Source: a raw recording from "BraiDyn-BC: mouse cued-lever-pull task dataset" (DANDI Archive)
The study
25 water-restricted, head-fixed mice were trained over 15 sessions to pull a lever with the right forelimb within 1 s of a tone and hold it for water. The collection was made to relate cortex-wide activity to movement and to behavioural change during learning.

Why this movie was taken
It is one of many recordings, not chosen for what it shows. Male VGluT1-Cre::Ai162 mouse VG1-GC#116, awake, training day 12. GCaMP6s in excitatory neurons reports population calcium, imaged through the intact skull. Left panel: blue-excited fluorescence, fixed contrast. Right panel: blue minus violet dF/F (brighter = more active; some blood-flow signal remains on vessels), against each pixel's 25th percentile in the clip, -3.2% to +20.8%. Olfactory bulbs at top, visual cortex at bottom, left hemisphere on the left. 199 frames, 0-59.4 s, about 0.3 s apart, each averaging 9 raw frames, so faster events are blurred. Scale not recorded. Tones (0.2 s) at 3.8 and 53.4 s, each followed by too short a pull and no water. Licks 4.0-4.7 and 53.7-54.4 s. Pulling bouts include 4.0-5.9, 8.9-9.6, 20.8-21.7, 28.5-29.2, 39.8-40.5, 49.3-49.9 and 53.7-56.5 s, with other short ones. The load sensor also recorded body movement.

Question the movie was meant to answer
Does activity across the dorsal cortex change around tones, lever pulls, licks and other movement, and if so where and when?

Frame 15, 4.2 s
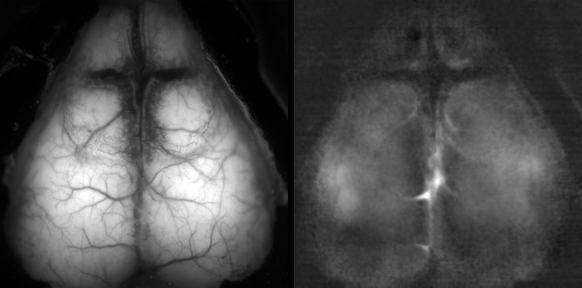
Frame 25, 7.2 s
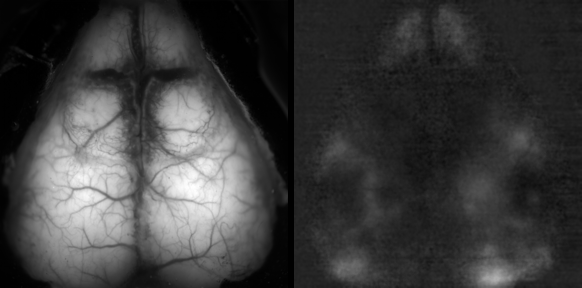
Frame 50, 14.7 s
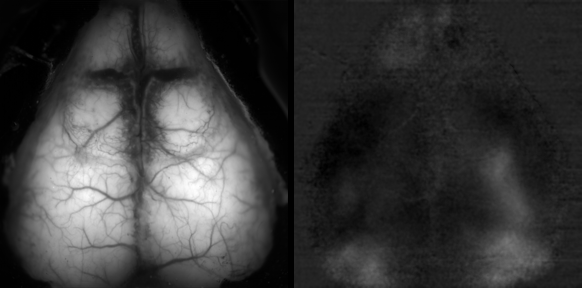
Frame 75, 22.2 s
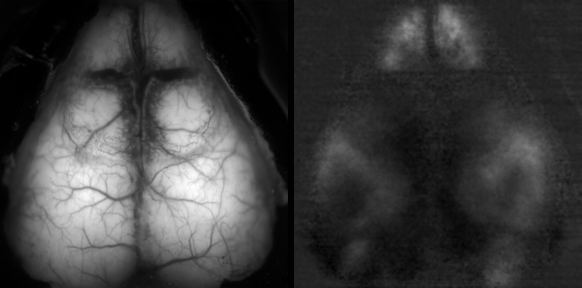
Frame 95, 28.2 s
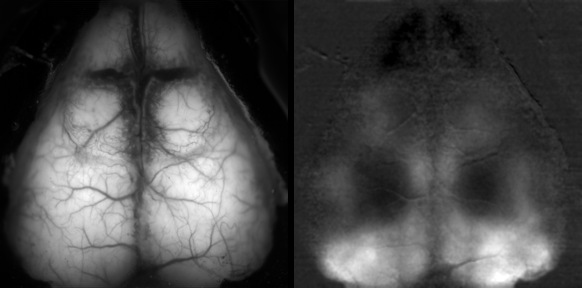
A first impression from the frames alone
Bulb activation is held back while the mouse licks and comes only after licking ends. Seen: at uncued pulls the bulbs brighten almost with onset (28.8 s for the 28.5 s pull, 59.4 s for the 59.2 s pull). In both cued trials they stay dim although the pull has begun (4.2, 53.7, 54.3, 54.6 s), then become strongly active after the last lick (peak 5.4-6.0 s; surge 54.9-55.2 s, against last licks at 4.7 and 54.4 s). Frontal and probable mouth cortex is active in that gap. So the bulbs do not simply follow the pull. Known: licking and breathing are coordinated by brainstem circuits, and bulb output depends on nasal airflow. Inference: licking, swallowing or attention to the cue may limit sniffing or suppress bulb output, with a rebound afterwards. Only two trials show it, and tone, licking and a longer pull are confounded.

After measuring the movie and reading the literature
Smell-centre activity peaks later when mouse licks
In one mouse on three days, the olfactory bulbs brightened within about a second of a lever pull made without licking, but when the mouse also licked the main brightening came later, while a true hold-back during the licking itself is clear in only some measurements.

The mechanism comes first because it is untested: no airflow, swallowing or pupil trace was available, so nothing here shows why bulb timing changes with licking.

What is seen is this. In 2 of 2 cued trials the bulbs stayed below the level of ordinary pulls for the first 0.9 s and then surged: half-rise came at 1.00 and 1.33 s, against a median of 0.38 s in nine unlicked pulls. The early deficit in these two trials appears in all eight ways of measuring the bulb (p=0.017-0.056).

I then pooled three days of mouse #116, aligned to pull onset: 11 short lick bouts against 14 unlicked pulls. Bulb signal at 1.5-1.95 s is higher with licking in all eight measures (p=0.0015-0.025). The early hold-back is less secure. It is present in 10 of 11 bouts by a bulb-internal pattern score, even in uncorrected blue, but in plain blue intensity only in 7 of 11 (p=0.28), and on the two other days alone seven of eight measures are not significant. 'Later' is therefore firmer than 'held back'. 'Only after licking ends' fails: half of 12 bouts reach half-rise before the last lick on the corrected trace, and the bulbs are not silent in long bouts.

Processing could produce part of the effect. Subtracting tissue near the frontal cortex exaggerates the early deficit, and vessel or scattered signal may hide it in plain blue. Averaging nine raw frames to 0.3 s limits timing, but a 0.15 s shift either way does not remove the result. Image motion is negligible. The clips are one-minute excerpts, so event numbers are small.

Pull length is the main rival. Lick trials have longer pulls, and at matched duration only peak time with surround subtracted differs (p=0.044). One lick without a pull dips and then rises. In mouse #109, ten uncued lick bouts also rise late, so a tone is not required there, but that mouse lacks unlicked pulls. Mouse #54 gave no significant difference.

Postponed sniffing is the likeliest cause, by inference: bulb neurons follow sniffing without odour (PMC7378796). The nearest print is the source paper, whose pull-aligned bulb trace resembles pupil dilation. What is left as new is the split into licked and unlicked pulls, in one mouse. It needs whole sessions, matched pulls and the nostril keypoints of the face videos.

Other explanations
1. Longer pull or posture, about 20%. Lick trials have longer pulls (0.5-2.8 against 0.3-1.2 s) and the duration-matched test is mostly non-significant. One lick without a pull argues against it. Not excluded.
2. Arousal: bulb follows a pupil-like time course (source text) that may last longer in engaged trials, about 10%. Would explain the later signal without a hold-back. Pupil was not available here.
3. Central inhibition of the bulb with rebound, about 8%. Frontal cortex is active in the gap, but a rebound is not shown: uncued peaks reach 15.2% against 8.8-10.8% after licks.
4. Attention to the tone, about 5%. Uncued licks in #109 also rise late; #116 has only two uncued lick bouts in these movies.
5. Signal mixing or processing, about 7%. Part of the early deficit comes from subtracting a surround that follows frontal cortex (r 0.54-0.85), which is more active in cued lick trials. Against: the bulb-internal pattern score in uncorrected blue needs no surround and still shows it, and the later signal appears in plain blue.

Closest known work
Nearest, PMC12307678 (source, opened): pull-aligned bulb trace with a pupil-like time course. New here: pulls with and without licks separated, in one mouse.
PMC7378796 (opened, passages): olfactory sensory neurons and bulb output neurons lock to sniffing without odour, anaesthetised and awake. Same link to breathing; no licking.
PMC3610170 (opened, passages): awake mouse bulb calcium fluctuates with sniff timing. Same kind of signal, odour-evoked; no lick analysis in passages returned.
PMC6030445 (opened, passages): sniffing changes with motivation, measured by anticipatory licks, and with bulb output responses. Odour task.
PMC6306510 (opened, passages): fast sniffing alters bulb output; licking is the read-out.
PMC3613706 (opened, passages): cites Welzl & Bures 1977, Weijnen 1984 and Cao 2012b for orofacial movements coordinated with breathing; no bulb. The cited originals were not opened.
PMC4887653 (opened, passage): breathing as a clock that may extend to licking; no bulb data.
PMC10328514 (opened, passages): licks and cue value in olfactory and motor cortex.
PMC4877487 (abstract only): bulb rhythm depends on nasal airflow.

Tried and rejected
- My first lick-versus-pull test took onset as the earlier of lick and pull, which favours a delay when licks lead the pull by up to 0.5 s. Redone from pull onset: early effect with surround subtracted weakens from -0.27 to -0.22 but stays (p=0.015).
- My surround could carry frontal signal; replaced by anterior core, bulb edge and pattern scores.
- My earlier view that uncorrected blue shows the same delay is withdrawn: it shows the later signal, but its early deficit, half-rise and peak-time differences are not significant.
- Frame timing shifted by +/-0.15 s: early deficit with surround subtracted remains (p=0.028, 0.0045).
- Motion: at most 0.05 px.
- Strict silence until the last lick: rejected.
- True rebound: not shown.
- Lick-duration slope in a check was a coding error, redone in a check (0.57).
- Ten searches showed no title or opening reporting lick-aligned bulb population signal.

